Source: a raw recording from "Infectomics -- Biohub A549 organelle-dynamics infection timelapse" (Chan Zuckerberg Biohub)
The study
Live A549 human lung adenocarcinoma cells carrying fluorescent reporters are filmed in 3D over time on Mantis, a label-free and light-sheet microscope, with or without dengue virus (MOI 5), to follow organelles during infection.

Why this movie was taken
It is one of 6 fields of the uninfected control, all in well C2; 30 fields are labelled dengue. Fields of one well may overlap. Row C wells look unlike row D whatever their label, so an unrecorded treatment is possible. Left panel: fluorescence, green = SEC61B (endoplasmic reticulum), magenta = pAL40 (viral infection reporter). From general knowledge, not the record, such flavivirus sensors are anchored in the ER and move into the nucleus once cut by the viral protease. Right panel: label-free phase of the same field, one plane. 67 frames, 30 min apart, from 3 h to 36 h after the other wells were infected (taking the archive's 'hours post perturbation' as the first frame); 0.227 µm per pixel. Fluorescence is a projection that may not span the cells' whole depth, at fixed contrast with gamma 0.7; bright parts can saturate. Bleaching, drift and focus are uncorrected.

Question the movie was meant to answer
Without added virus, how do the cells, their ER and the reporter look and behave over this period?

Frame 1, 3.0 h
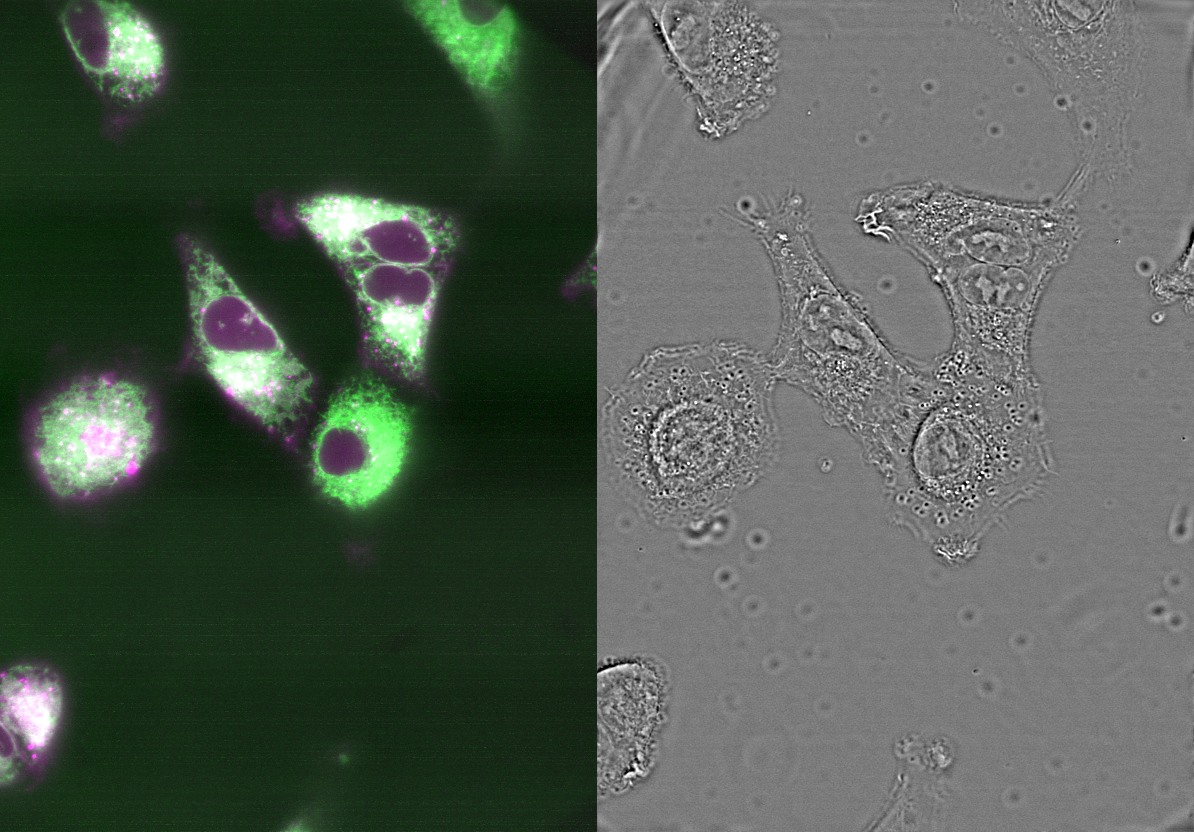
These uninfected A549 cells, spread and adherent, show the resting state against which dengue would be judged. SEC61B is a tail-anchored subunit of the translocon, the channel that feeds new proteins into the ER, so it marks the whole ER membrane, including the nuclear envelope. Dengue replicates on this membrane. Sensors like pAL40 are typically held there until the viral protease cuts them, freeing a fragment to enter the nucleus. Without virus, the reporter should stay largely at the ER.

At 3 h the ER looks healthy: thin rims outline the nuclei, dense ER is packed to one side of most of them, and a lacy network reaches toward the periphery. Small SEC61B-positive patches within some nuclei are probably envelope folds. Phase shows clear nucleoli and, in the flatter cells, many droplets or vacuoles. Two nuclei lie pressed together with ER masses on opposite sides, so these are either close neighbours, perhaps recent daughters, or one binucleate cell.

The reporter overlaps the ER, but also forms puncta, possibly lysosomes or aggregates, and faintly marks cell margins. Its level differs between cells; one SEC61B-rich cell has little. Nuclei already carry weak reporter-channel signal, so this baseline, from leak, background cleavage or autofluorescence, cannot by itself indicate infection.

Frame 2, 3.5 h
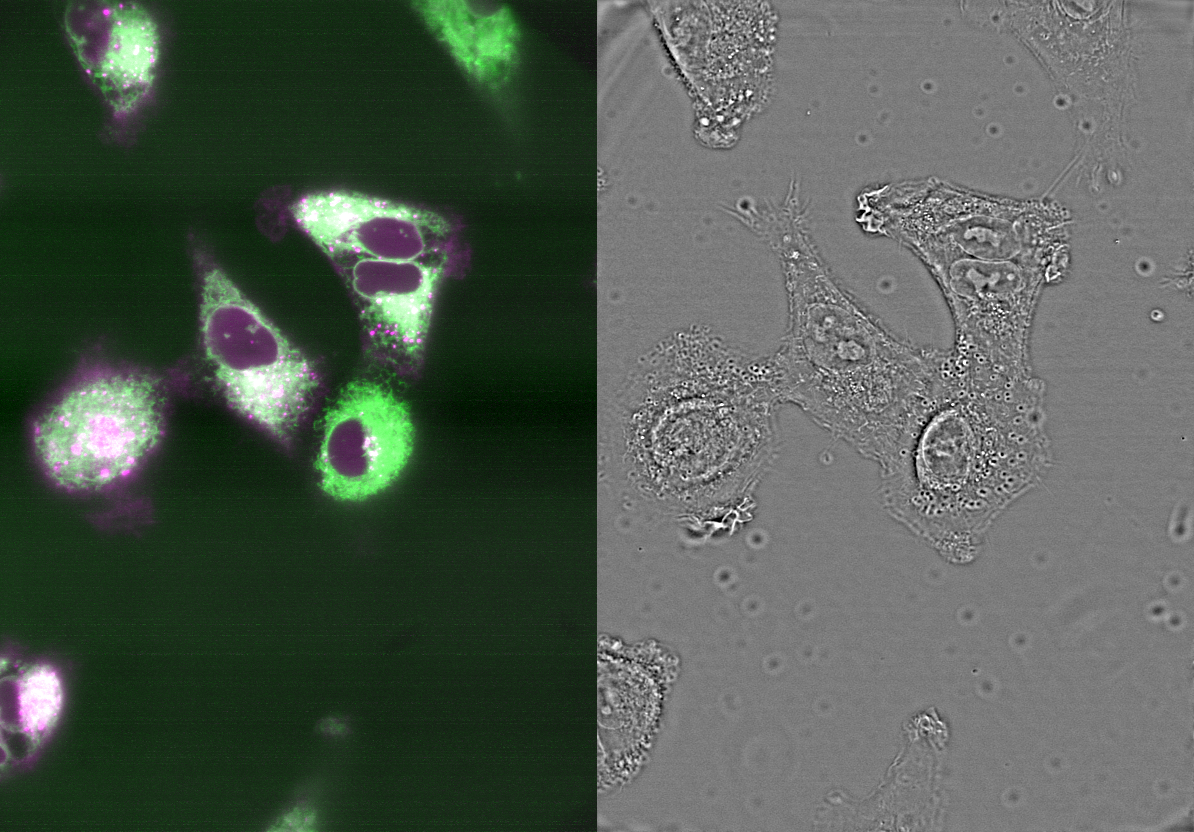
The cells are actively remodelling their edges while the ER stays whole. New ruffles appear in phase beneath the round, vacuole-rich cell and at one corner of the paired cells. Both carry faint reporter signal but almost no SEC61B. Ruffles are thin actin-driven sheets that ER tubules usually enter late, so some reporter-channel signal is probably cytosolic or at the plasma membrane, rather than all ER-anchored.

In the SEC61B-rich cell, puncta in the reporter channel now cluster beside the nucleus, which has changed from round to indented on that side. This could be lysosomes or Golgi-related vesicles gathering near the centrosome and pressing into the nucleus, though a rotation of the nucleus or a shift in the imaged depth could also reveal them. Puncta in neighbouring cells have rearranged too, as expected for mobile vesicles.

The intranuclear SEC61B patches in the spindle-shaped cell persist, which favours stable envelope folds. Nuclear reporter signal has not clearly risen, so the uninfected baseline holds.

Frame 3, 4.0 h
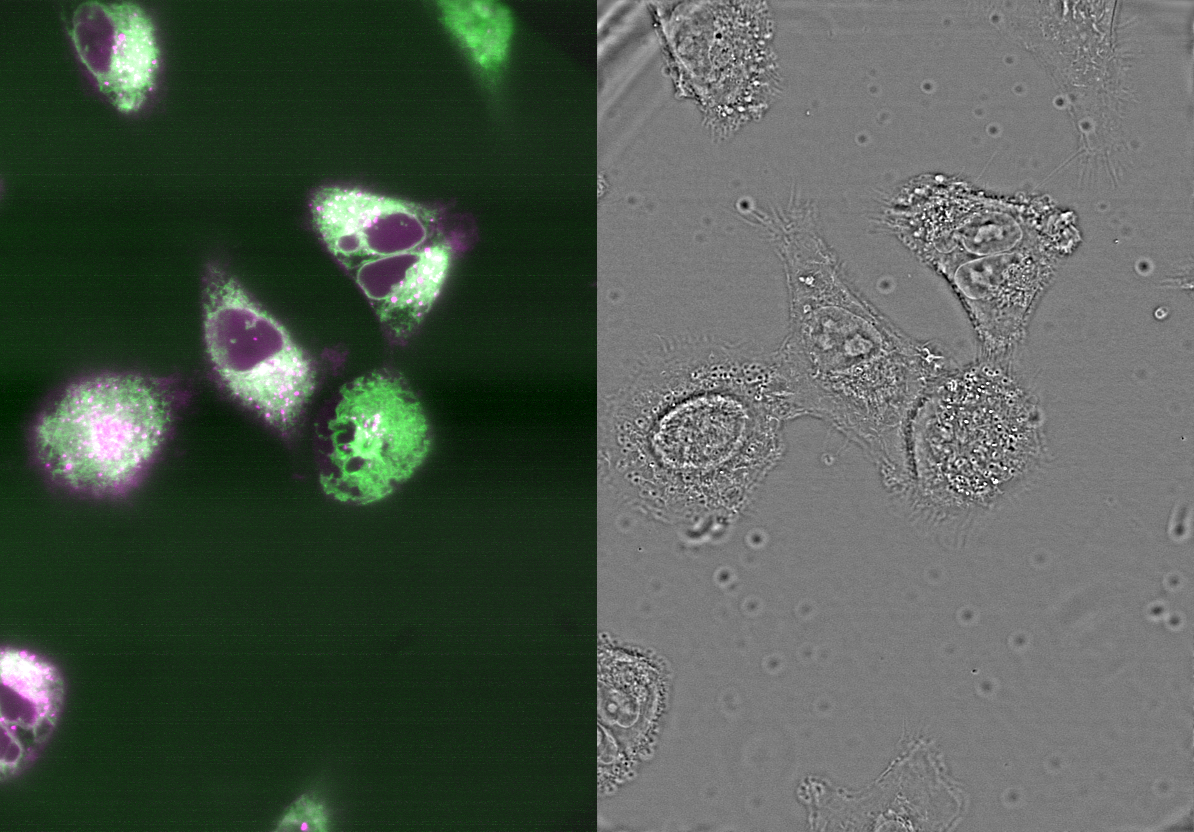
The SEC61B-rich cell has contracted and reorganised sharply. Phase shows its broad margin drawn in to a compact, droplet-filled body with fine processes beyond it, probably retraction fibres. Its indented nucleus is no longer recognisable. Coarse ER strands now surround several small gaps, with reporter puncta near the centre. The cell could be rounding for mitosis, but no condensed chromosomes are visible. Stress contraction, or a lobed nucleus lifted partly out of the imaged depth, would also fit.

The paired cells have also shortened, withdrawing one ruffle. Beside the upper nucleus, a small SEC61B-rimmed compartment, already faintly present at 3 h, now stands out with nucleus-like reporter signal, so it is probably a micronucleus or a lobe joined out of view. The lower nucleus has become wedge-shaped where dense ER and puncta press against it, suggesting that cytoplasmic rearrangement deforms nuclei.

A new ruffle at the spindle-shaped cell's edge again has reporter signal with little SEC61B, supporting a non-ER pool. Nuclear reporter signal shows no clear rise.

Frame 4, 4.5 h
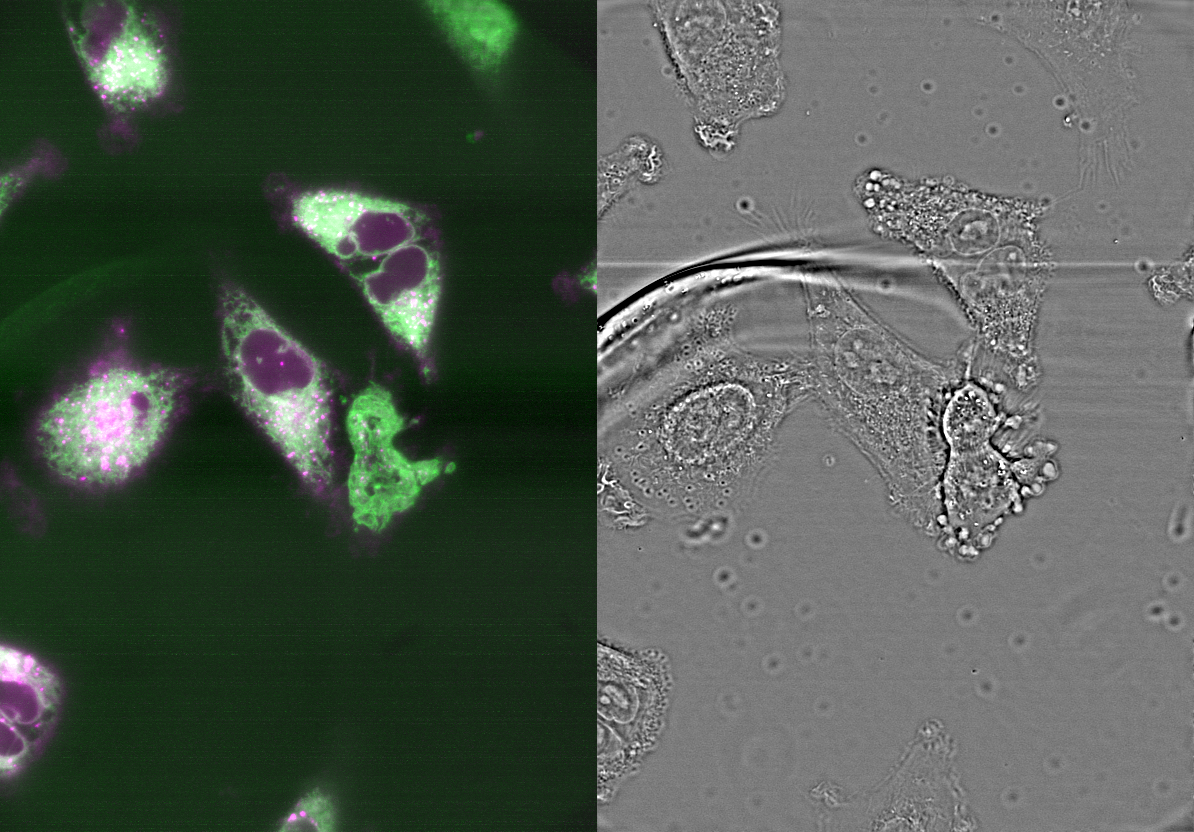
The SEC61B-rich cell has gone from contraction to violent cortical activity. Its body is now pinched into a smaller and a larger lobe, with blebs crowded along one side. Blebs form when actomyosin pressure pushes membrane off the cortex, and SEC61B already fills some of them. The ER is condensed but still continuous through the waist, and the cluster of reporter puncta has dispersed. The waist could be a cleavage furrow, but the lobes are unequal and no clear pair of chromosome masses or new nuclei is visible. Early apoptosis or a non-lethal contraction therefore remains possible.

The lower of the paired nuclei has changed from a wedge to a notched, two-lobed shape, so its deformation is changeable. The small SEC61B-rimmed compartment persists beside the upper nucleus, still fitting a micronucleus or lobe.

New ruffles on the upper-left and round cells again carry reporter signal with little SEC61B. Nuclear reporter signal remains at baseline.

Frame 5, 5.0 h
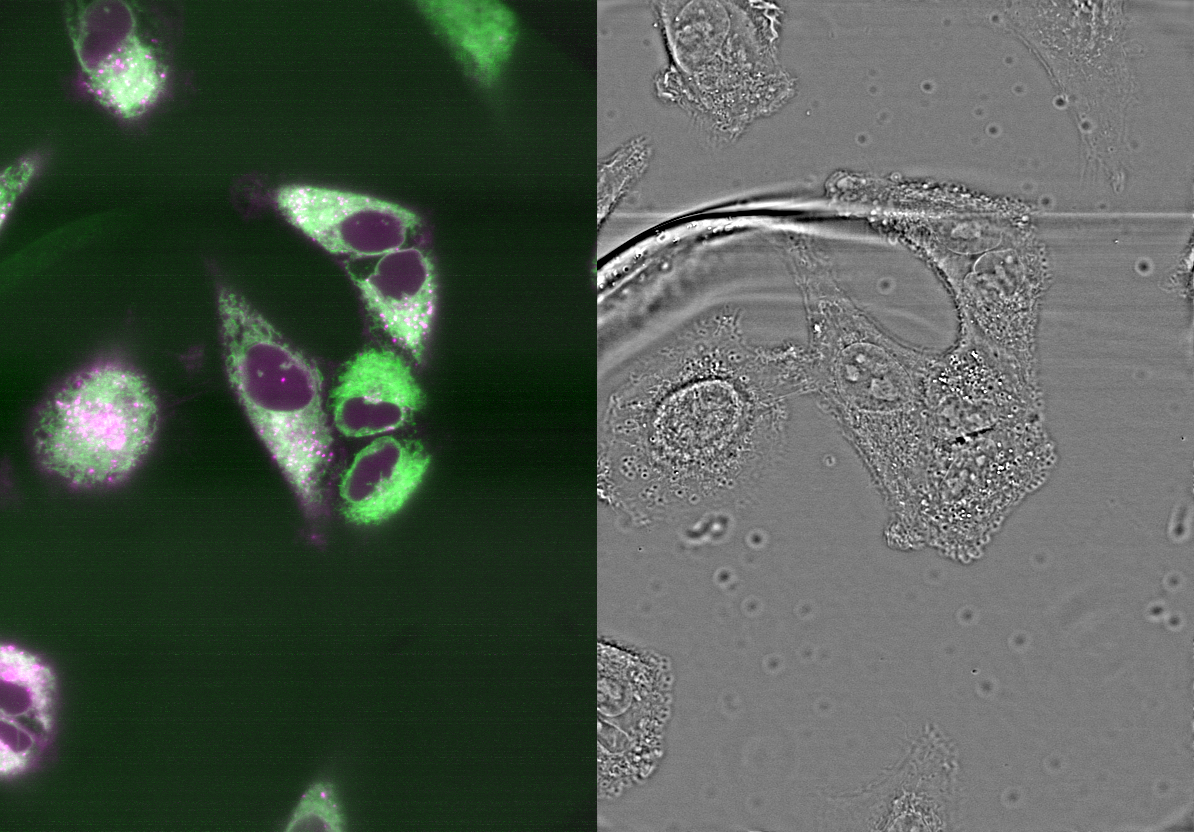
The SEC61B-rich cell has divided: the earlier contraction was mitotic rounding and the blebbing waist was cytokinesis, so the apoptosis alternative can be dropped. Two nuclei with complete SEC61B rims now face each other. In phase, the blebs are gone, the daughters have flattened, and a short dark cleft marks their boundary. Whether they are still joined by a midbody cannot be seen.

Each daughter has inherited abundant ER, massed on the side away from its sister. Each nucleus is indented on that side, with reporter puncta beside the upper one's notch, probably where the centrosome and Golgi are gathering. The paired cells share this layout, which strengthens the idea that they are recent daughters.

Both new nuclei already carry weak reporter-channel signal, suggesting that a soluble pool enters or is trapped as the envelope re-forms, although autofluorescence remains possible. Division can therefore restore the nuclear baseline without virus.

Beside the upper paired nucleus, the small compartment is no longer visible, which favours a changeable lobe over a stable micronucleus, unless it left the imaged depth.

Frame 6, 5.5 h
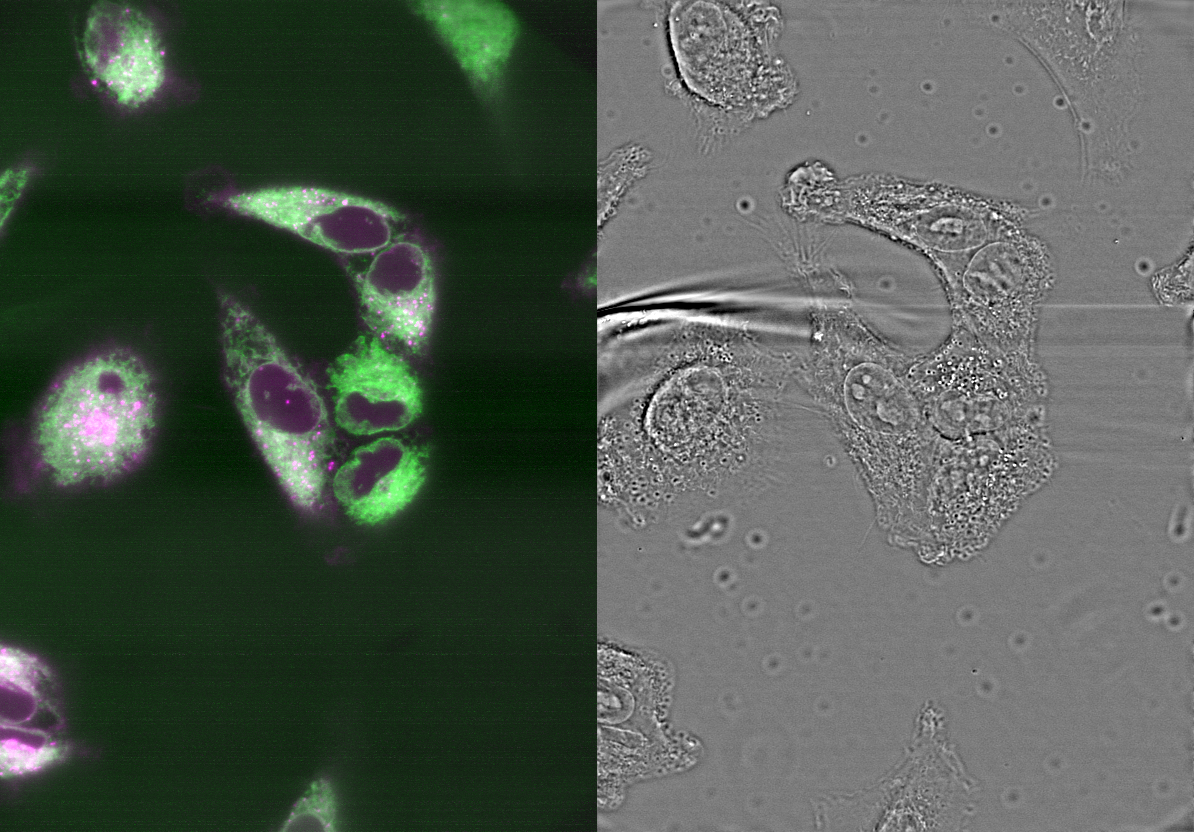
The new daughters are settling into interphase. The dark cleft between them has faded in phase as they flatten further, and the upper daughter's ER has spread into a ragged-edged fan. Both nuclei keep their indentations on the side away from the sister, the upper one now a deep kidney shape. The centrosome, Golgi or packed ER probably still press there.

The upper paired cell is migrating away from its partner: its ER tapers toward a new, strongly refracting ruffle, and its nucleus has shifted the same way. The ruffle again carries reporter signal ahead of most SEC61B, as expected if ER follows actin-driven protrusion. The lower nucleus has lost its notch and rounded, so that deformation was reversible.

In the round cell, a SEC61B-free gap with nucleus-like reporter signal lies within the nuclear outline seen in phase, so it is probably a nuclear tip entering the imaged depth, though a vacuole is possible. The reporter's nuclear baseline shows no clear rise.

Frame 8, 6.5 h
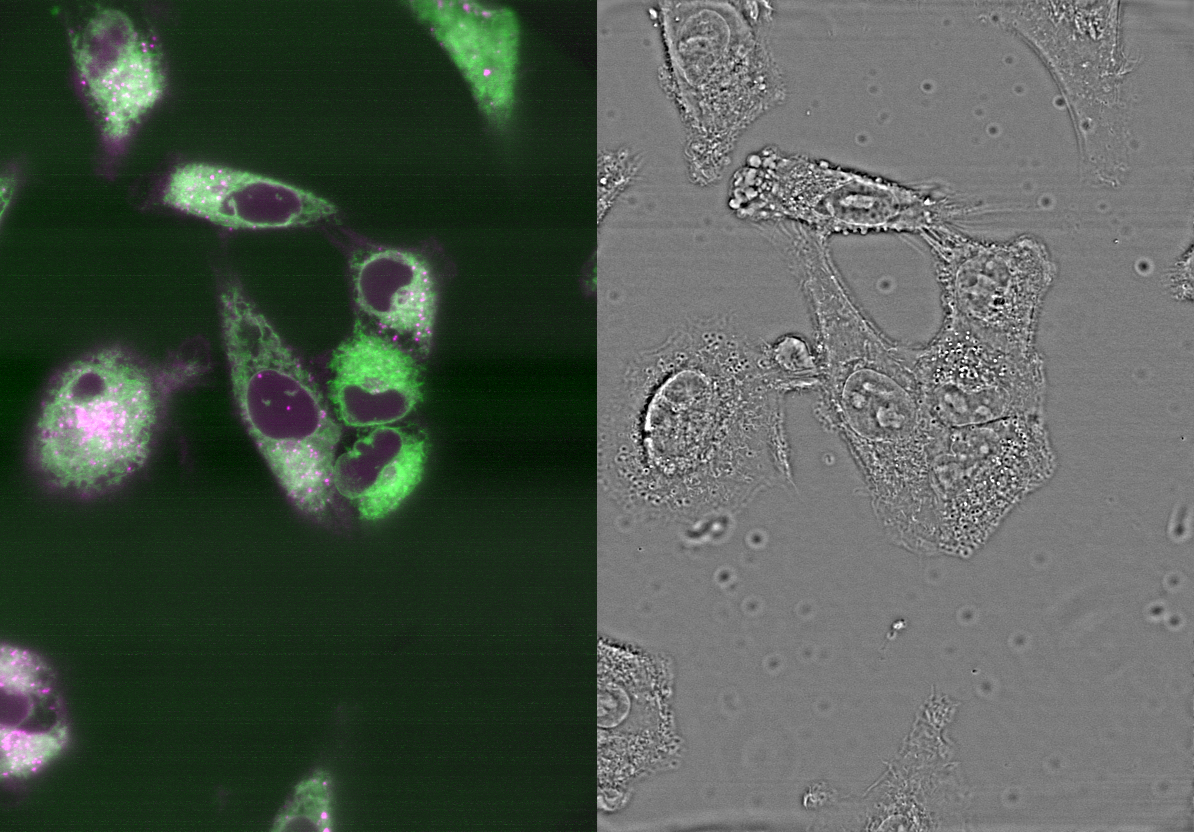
The upper paired cell has crawled clear of its partner. Its ER, tapered forward at 5.5 h, has become a blunt front behind a ruffling, bleb-like edge, while ER now tapers to the rear. Phase shows thin strands still joining it to its former neighbour, probably retraction fibres at adhesions that have not yet let go. This establishes two separate cells rather than one binucleate cell.

The partner's nucleus, rounded at 5.5 h, became lobed and then kidney-shaped, its notch facing dense ER and reporter puncta. Indentation therefore recurs on the ER-rich side, consistent with packed ER or the centrosome-Golgi region pressing there.

The round cell appears to have extended a process toward the spindle-shaped cell. Its ruffled tip carried mainly reporter signal at first, and now some SEC61B reaches into it, supporting ER entry after protrusion. The daughters remain closely apposed, with their boundary sharper again in phase, so its earlier fading was not lasting. Nuclear reporter signal shows no clear rise.

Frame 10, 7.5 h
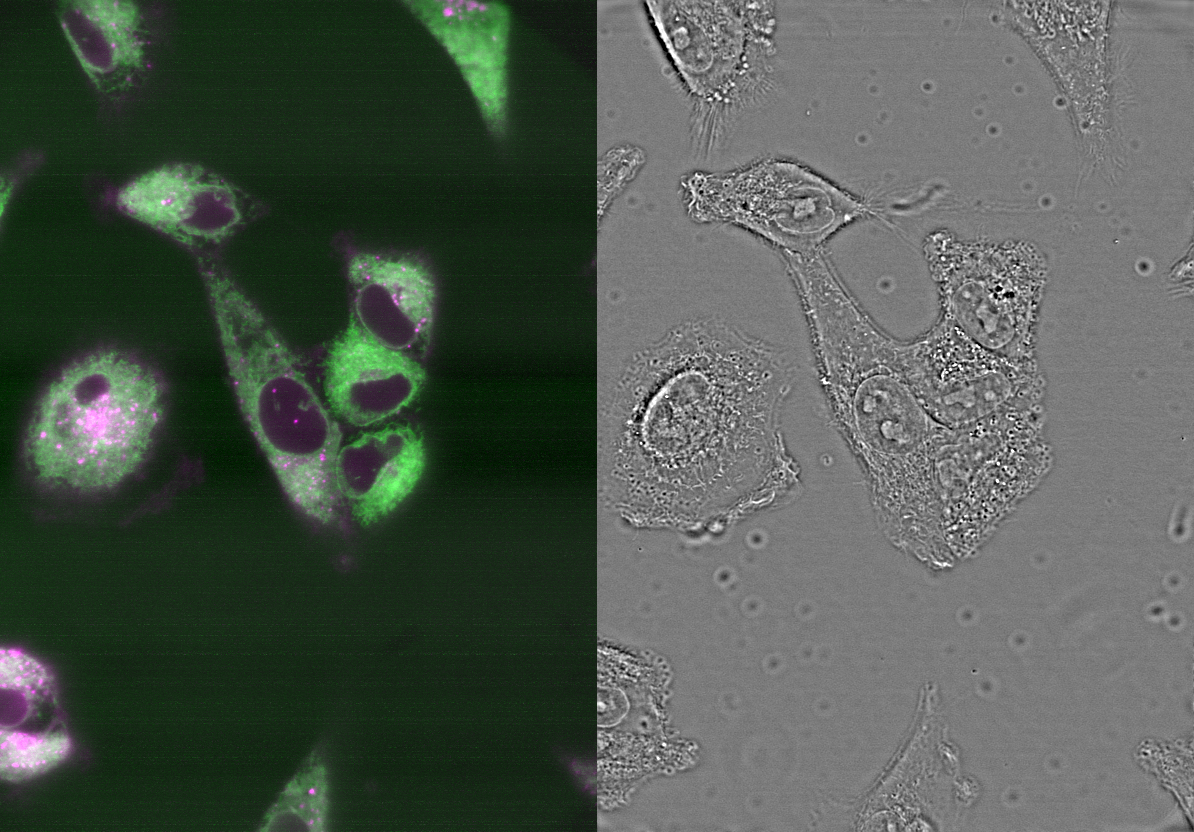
The migrating cell has released its rear attachment and pulled its body forward. It first shortened into a compact shape with a blurred nucleus, then flattened again, restoring a clear SEC61B envelope and a loose ER network behind the nucleus. The strands to its former partner thinned and then parted, leaving only a short trailing remnant, as expected when actomyosin contraction breaks rear adhesions. It still touches the spindle-shaped cell's process.

The neighbour ahead has pulled back, leaving a brush of retraction fibres. As the two edges had come close, this may be contact inhibition of locomotion, though spontaneous retraction would look similar.

The round cell's process was exploratory: it withdrew within half an hour, and a broad lamella with a ruffled edge then spread on another side, again carrying reporter with little SEC61B. The former partner's nucleus lost its notch and became a smooth oval despite adjacent dense ER, so packing alone does not fix nuclear shape. Nuclear reporter signal has roughly halved since 3 h in step with the cytoplasm, probably bleaching rather than a shift between compartments.

